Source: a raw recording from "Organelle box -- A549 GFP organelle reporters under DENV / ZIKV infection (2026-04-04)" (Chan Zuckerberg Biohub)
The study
Live A549 human lung adenocarcinoma cells, each well carrying one GFP-tagged organelle marker, were imaged in 3D on a spinning-disk confocal under three conditions: uninfected, dengue virus and Zika virus. For this marker there is one well per condition, with nine fields each.

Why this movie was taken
It is one field of the dengue well (C5) in a systematic collection, not chosen for what it shows. Left panel: GFP-tagged RPL36, a ribosome marker, as a maximum projection that may not span the cells' whole depth, shown with gamma 0.7; the brightest parts can saturate. Right panel: label-free phase of the same field, one plane, reconstructed from brightfield. Five frames, at 0, 6, 12, 18 and 24 h after the first; filming began a few hours after virus was added, exact delay and dose not given. Scale 0.352 µm per pixel. No channel reports which cells are infected. Cells can move, divide or detach unseen between frames, and bleaching, drift and focus are uncorrected. Fields of one well may overlap and are not independent replicates.

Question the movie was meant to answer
Do the distribution or brightness of the RPL36 signal, and the cells' shape and number, change over 24 h in a dengue-exposed well, and does any change differ from the uninfected and Zika wells?

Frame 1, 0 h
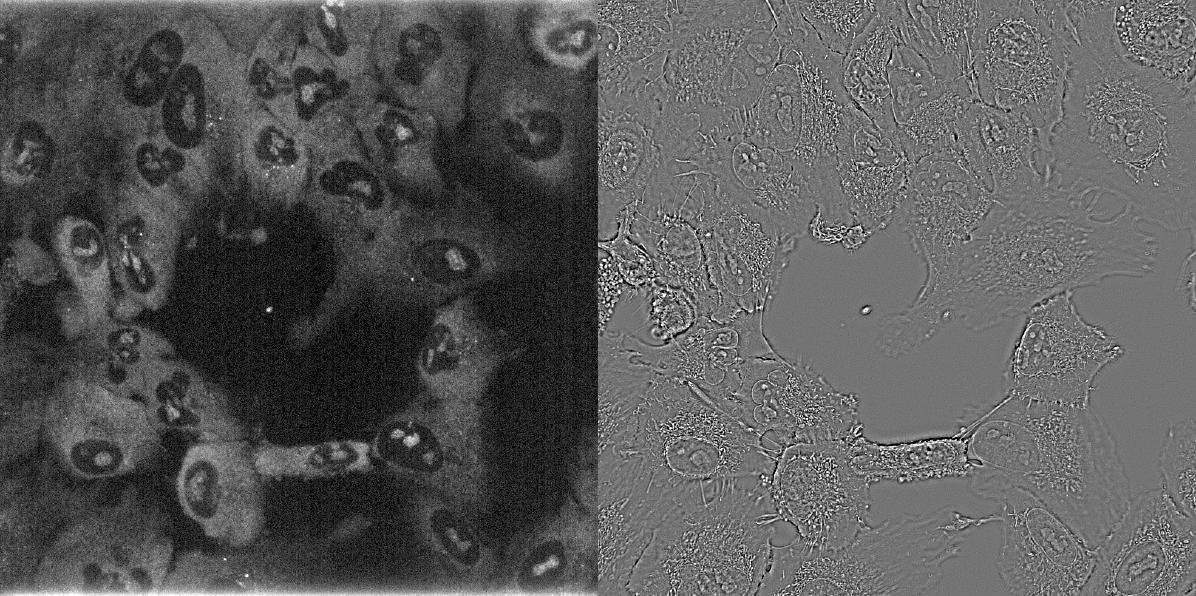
These A549 lung carcinoma cells carry GFP on RPL36, a protein of the large ribosomal subunit, so the tag follows ribosome production as well as mature ribosomes. Ribosomal proteins are made in the cytoplasm, imported into the nucleus and built into pre-60S particles in the nucleolus, which are then exported to join 40S subunits in translation. The cells show that layout now: the cytoplasm carries a diffuse signal, the nucleoplasm is dark, and one to several irregular nucleoli shine within it, consistent with ongoing subunit assembly, although a single frame cannot give its rate.

Dengue brings in a positive-strand RNA genome that host ribosomes must translate, largely at the ER, and in other work it suppresses host translation while sparing its own. The test is whether this demand, or the cell's antiviral and stress responses, alters nucleoli, cytoplasmic ribosomes or survival.

Most cells are still flat and attached, with intact nuclei, around a cell-free gap into which one thinly spread cell extends a broad protrusion. A few cells at the left are compact and rough-textured, probably stressed or dying. RPL36 level varies between neighbours, perhaps through expression or cell thickness, and sparse cytoplasmic puncta could be lysosomes or tag aggregates. Nothing here identifies infected cells.

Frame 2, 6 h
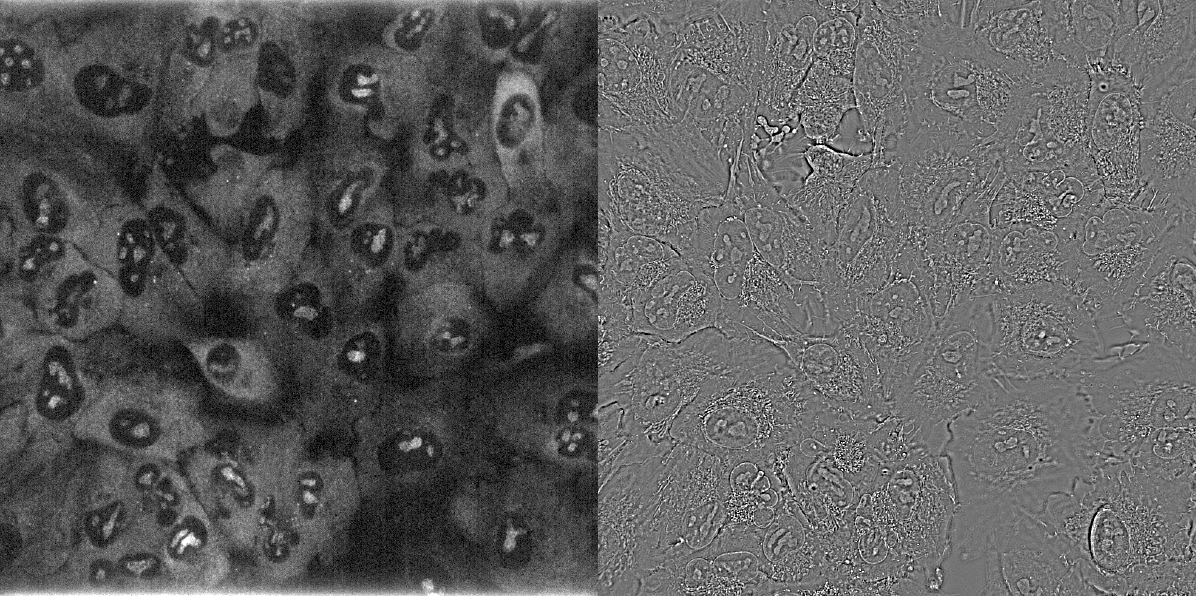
The epithelial sheet now covers most of the former gap, so these cells still spread and crawl after exposure to dengue. Only a narrow space is left near the top, beside a small refractile cluster, with thin or bare areas at lower right. Roughly 40 nuclei are in view against just under 30 at 0 h, probably too many for six hours of division alone, so migration from the edges probably contributed. Most cells cannot be matched one to one, but a weakly labelled cell from the gap's lower edge appears to keep its place and its nucleolar pattern, which makes field drift an unlikely reason for the filled gap. The rough, compact cells at the left are gone from view, whether detached or displaced.

Ribosome production looks intact: RPL36 still fills compact, irregular nucleoli inside dark nucleoplasm and spreads through the cytoplasm, with no nucleolar dispersal or general cytoplasmic loss. Two compact cells have brighter cytoplasm and relatively faint nucleoli. Similar cells were already present at 0 h and also occur in uninfected fields, so thicker cytoplasm around the nucleus is a likelier reason than infection. Either dengue has not yet disturbed this layout, or few cells are infected, or any effect lies in translation itself, which RPL36 position does not report.

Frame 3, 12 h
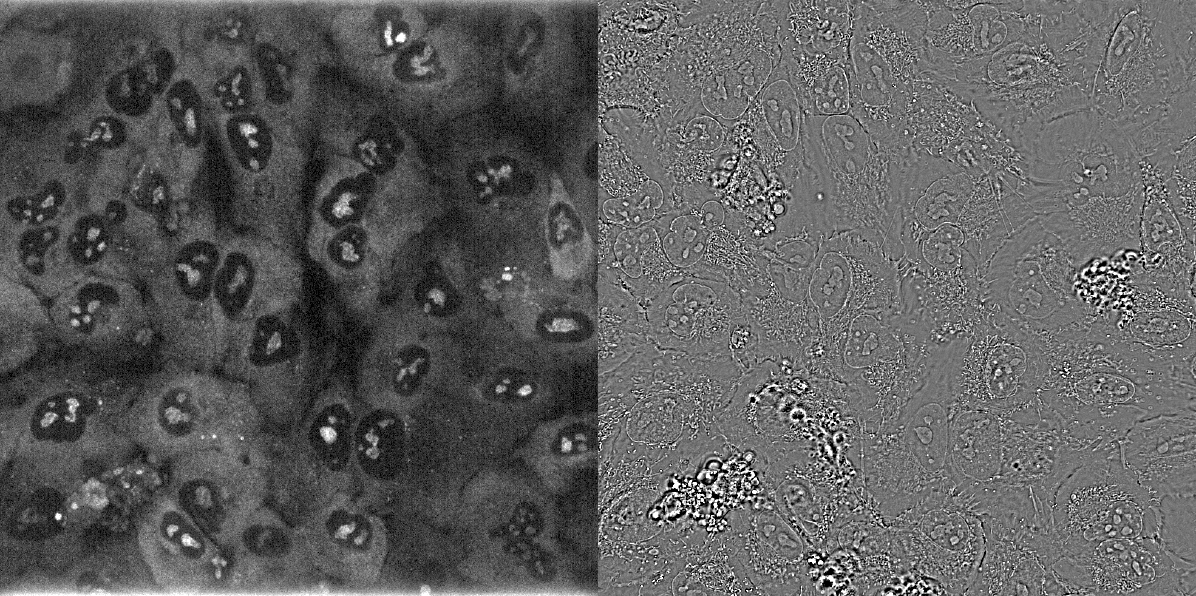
Some cells in or on the sheet are now dying, while most of their neighbours keep a normal ribosome layout. Several coarse, refractile, blebbed clusters have appeared since 6 h, scattered among flat cells and together covering about 3% of the field, where almost none was seen before. In at least two, RPL36 lies in uneven patches and very bright granules with no recognisable dark nucleus or nucleoli. This fits cell fragmentation, probably apoptotic, with ribosomal material condensed or packed into debris, though autofluorescence could add to the granules. The clusters could also have floated in and settled.

The survivors still concentrate RPL36 in compact, irregular nucleoli and spread it through the cytoplasm, so ribosome assembly probably continues and there is no sheet-wide nucleolar collapse. They also cover the former gap.

A second dengue field also has such clusters at this time, while two uninfected and two Zika fields have none, so the death looks excessive for this well. With one well per condition that is an association: crowding or the well itself could contribute, and in other work A549 cells all infected with dengue looked much like uninfected ones at 28 h [PMC3966871].

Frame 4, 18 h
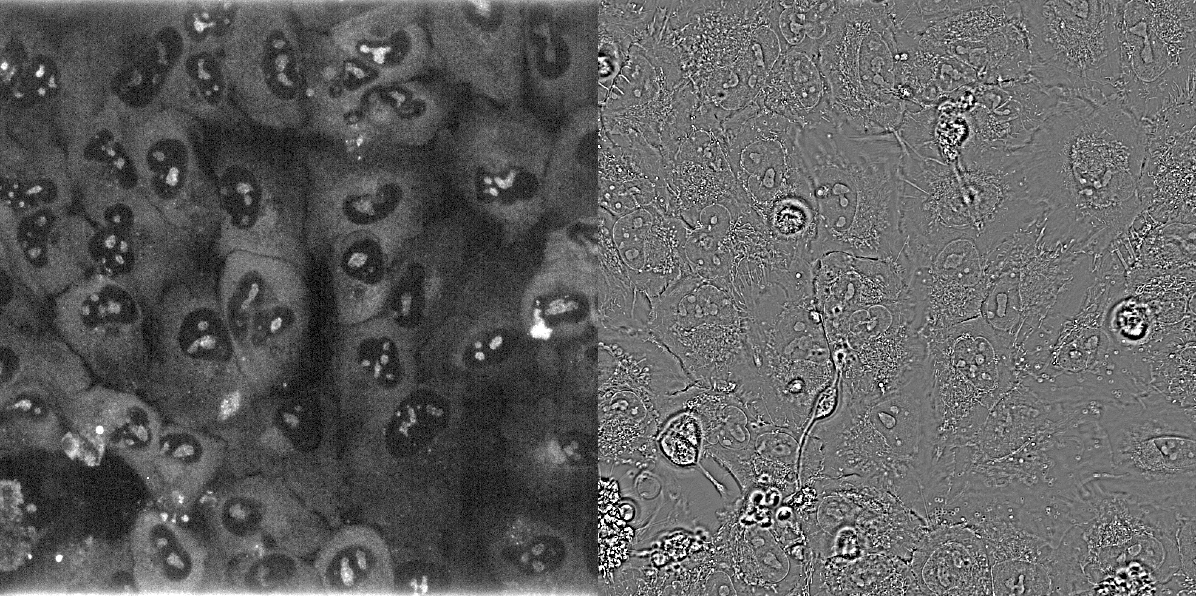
Cell loss continues: some cells have now shrunk into small, refractile bodies, and a cell-free gap has opened at the lower left beside rough debris. At 12 h this spot held a coarse cluster and a flat cell with a large, dim nucleus. A neighbour with two nucleoli at the gap's margin has moved only about 5 µm, so the gap opened in place, as cells died, detached or withdrew, rather than drifting into view. One narrow spindle-shaped body hangs on a long, thin strand, and another compact body keeps a short tail. These are probably remnants of cells that contracted while still anchored, although stretched debris or migrating tails could look similar. RPL36 is bright and patchy in several of these bodies, without a recognisable nucleus, consistent with condensed cytoplasm. At least one round body has little matching signal, so it may be poorly labelled or outside the projected depth.

Several coarse clusters from 12 h are no longer in their earlier places, so debris has moved or detached.

Attached cells keep RPL36 in compact nucleoli and cytoplasm, including one apparent binucleate cell (or two overlapping cells). Death therefore remains patchy, without sheet-wide nucleolar disruption. Two Zika fields now show refractile clusters as well, while two uninfected fields still lack them, which fits a virus-linked loss but does not prove it.

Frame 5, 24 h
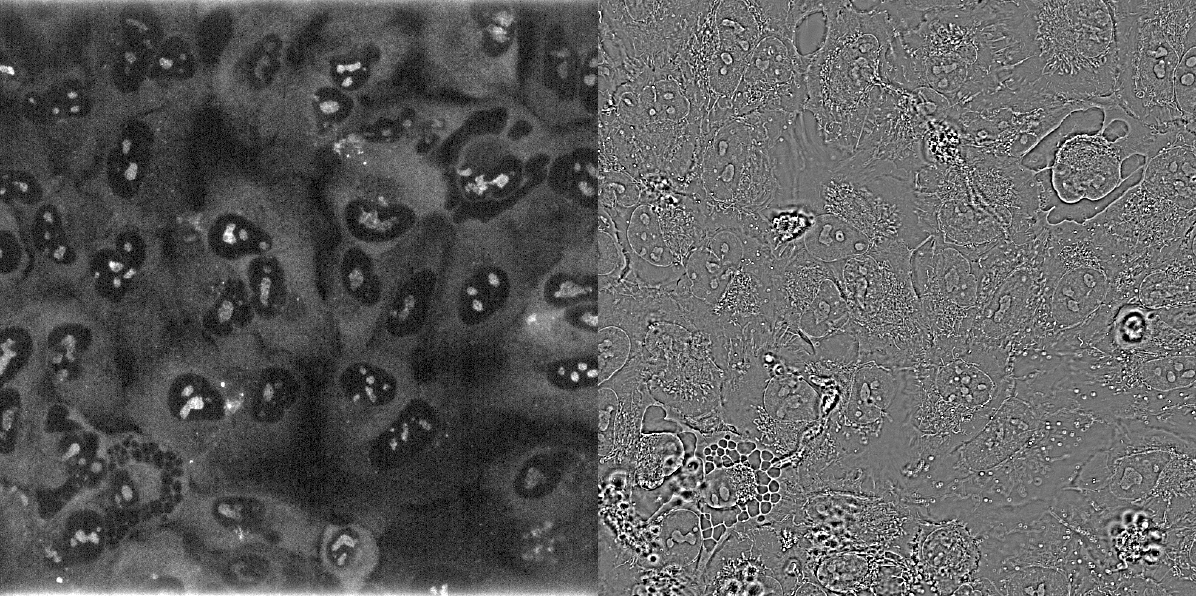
Three attached cells now sit among smooth-walled compartments not evident at 18 h. One, beside the lower-left debris, is ringed by a honeycomb of spaces mostly 2-5 µm across, with thin walls carrying cytoplasm-like signal. A rounded cell pressed against it is rimmed by larger lobed spaces, and a third, at upper right, by crescents up to about 25 µm long. RPL36 in the honeycomb and crescents is as low as over the bare gap at 18 h, so little cytoplasm lies above or below them. Fluid-filled vacuoles probably explain the honeycomb. Around the upper-right cell, retraction is plausible: a cell with a similar nucleolar group lay flat and widely spread there at 18 h and is now a rounded body about 24 µm wide. Vacuoles or enclosure by a neighbour remain possible. Zika can cause vacuolation in other cells [PMC7697661], but so can general stress. All three cells keep nucleoli, so none has disintegrated.

Cells have largely covered the lower-left gap. Several bodies stay nearly in place while recognisable nuclei shift in different directions, so migration explains this better than drift. The spindle-shaped body has become shrunken and crumpled, as a dying remnant would.

Most cells still pair compact nucleoli with cytoplasmic RPL36, so 24 h brings local damage without general ribosomal disruption. A Zika field shows similar honeycombs at this time and two uninfected fields none, but one well per condition cannot settle the cause.

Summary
RPL36 enters the nucleus, joins pre-60S particles in nucleoli and leaves in subunits that support cytoplasmic translation, which dengue needs to make its proteins. Throughout the movie, most A549 cells keep this layout: compact nucleoli, dark nucleoplasm and diffuse cytoplasmic signal. Assembly probably continues, although steady-state images cannot measure its rate, nor the translation that dengue represses in other work [PMC5225315].

At 0 h the sheet surrounds a large gap, which cells largely cover by 6 h, probably by spreading and crawling. By 12 h, coarse refractile clusters, some with patchy RPL36 and no recognisable nucleus, suggest fragmented cells. At 18 h, compact bodies, one on a long strand, and a gap opened where a cell and debris had been suggest continued cell loss. By 24 h cells have largely covered that gap, the spindle-shaped body has crumpled, and three attached cells with nucleoli lie among smooth-walled spaces, probably vacuoles in one. The sheet thus tolerates scattered damage and refills its gaps.

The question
Partly answered. RPL36 distribution stays broadly stable in attached cells (0-24 h). Nucleoli gain contrast against cytoplasm, from a median ratio of about 1.5 at 0 h to 2.5 at 24 h, but one uninfected field also rises (1.7 to 2.3) and a second dengue field does not (2.7 to 2.6). This is therefore not a dengue signature, and focus, cell thickness and bleaching affect it. Nuclei in view rise from just under 30 to about 40 by 6 h, through migration and division in unknown shares.

Cell shape does differ between wells. Refractile clusters and bodies cover about 3% of this field from 12 h and also appear at 12 h in a second dengue field. They appear by 18 h in two Zika fields and are essentially absent from two uninfected fields through 24 h. This links death to virus-exposed wells, earlier with dengue, but there is one well per condition, the uninfected fields started sparser, and deaths cannot be counted. Without an infection marker, the stable cells may be uninfected and no single damaged cell can be assigned to dengue.

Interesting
1. A honeycomb of RPL36-excluding spaces surrounds a nucleolus-bearing cell at 24 h. Similar honeycombs occur in a Zika field at 24 h but were not seen in two uninfected fields. They could be swollen endosomes, macropinosomes or ER, from infection or stress. I am fairly confident of vacuolation, not of its cause. Frequent imaging with ER and endolysosomal markers, fluid-phase dextran and dengue NS3 or dsRNA staining would test this in all three conditions.

2. Larger crescents or lobes rim two rounded, nucleolus-bearing cells at 24 h. One was probably flat and well spread at 18 h, so retraction from neighbours is a good candidate, but vacuoles or one cell enclosed by another remain possible; confidence is low. Membrane labelling and 3D stacks would show whether a second cell encloses each, and external dye whether the spaces open outside.

3. Compact cells with bright cytoplasm but relatively faint nucleoli occur at 0 and 6 h here and in uninfected fields. Thicker cytoplasm or mitotic exit therefore explains them better than dengue-reduced nucleolar assembly; confidence is moderate. Single-plane ratios, fibrillarin staining and 5-ethynyluridine labelling of new RNA would distinguish these.

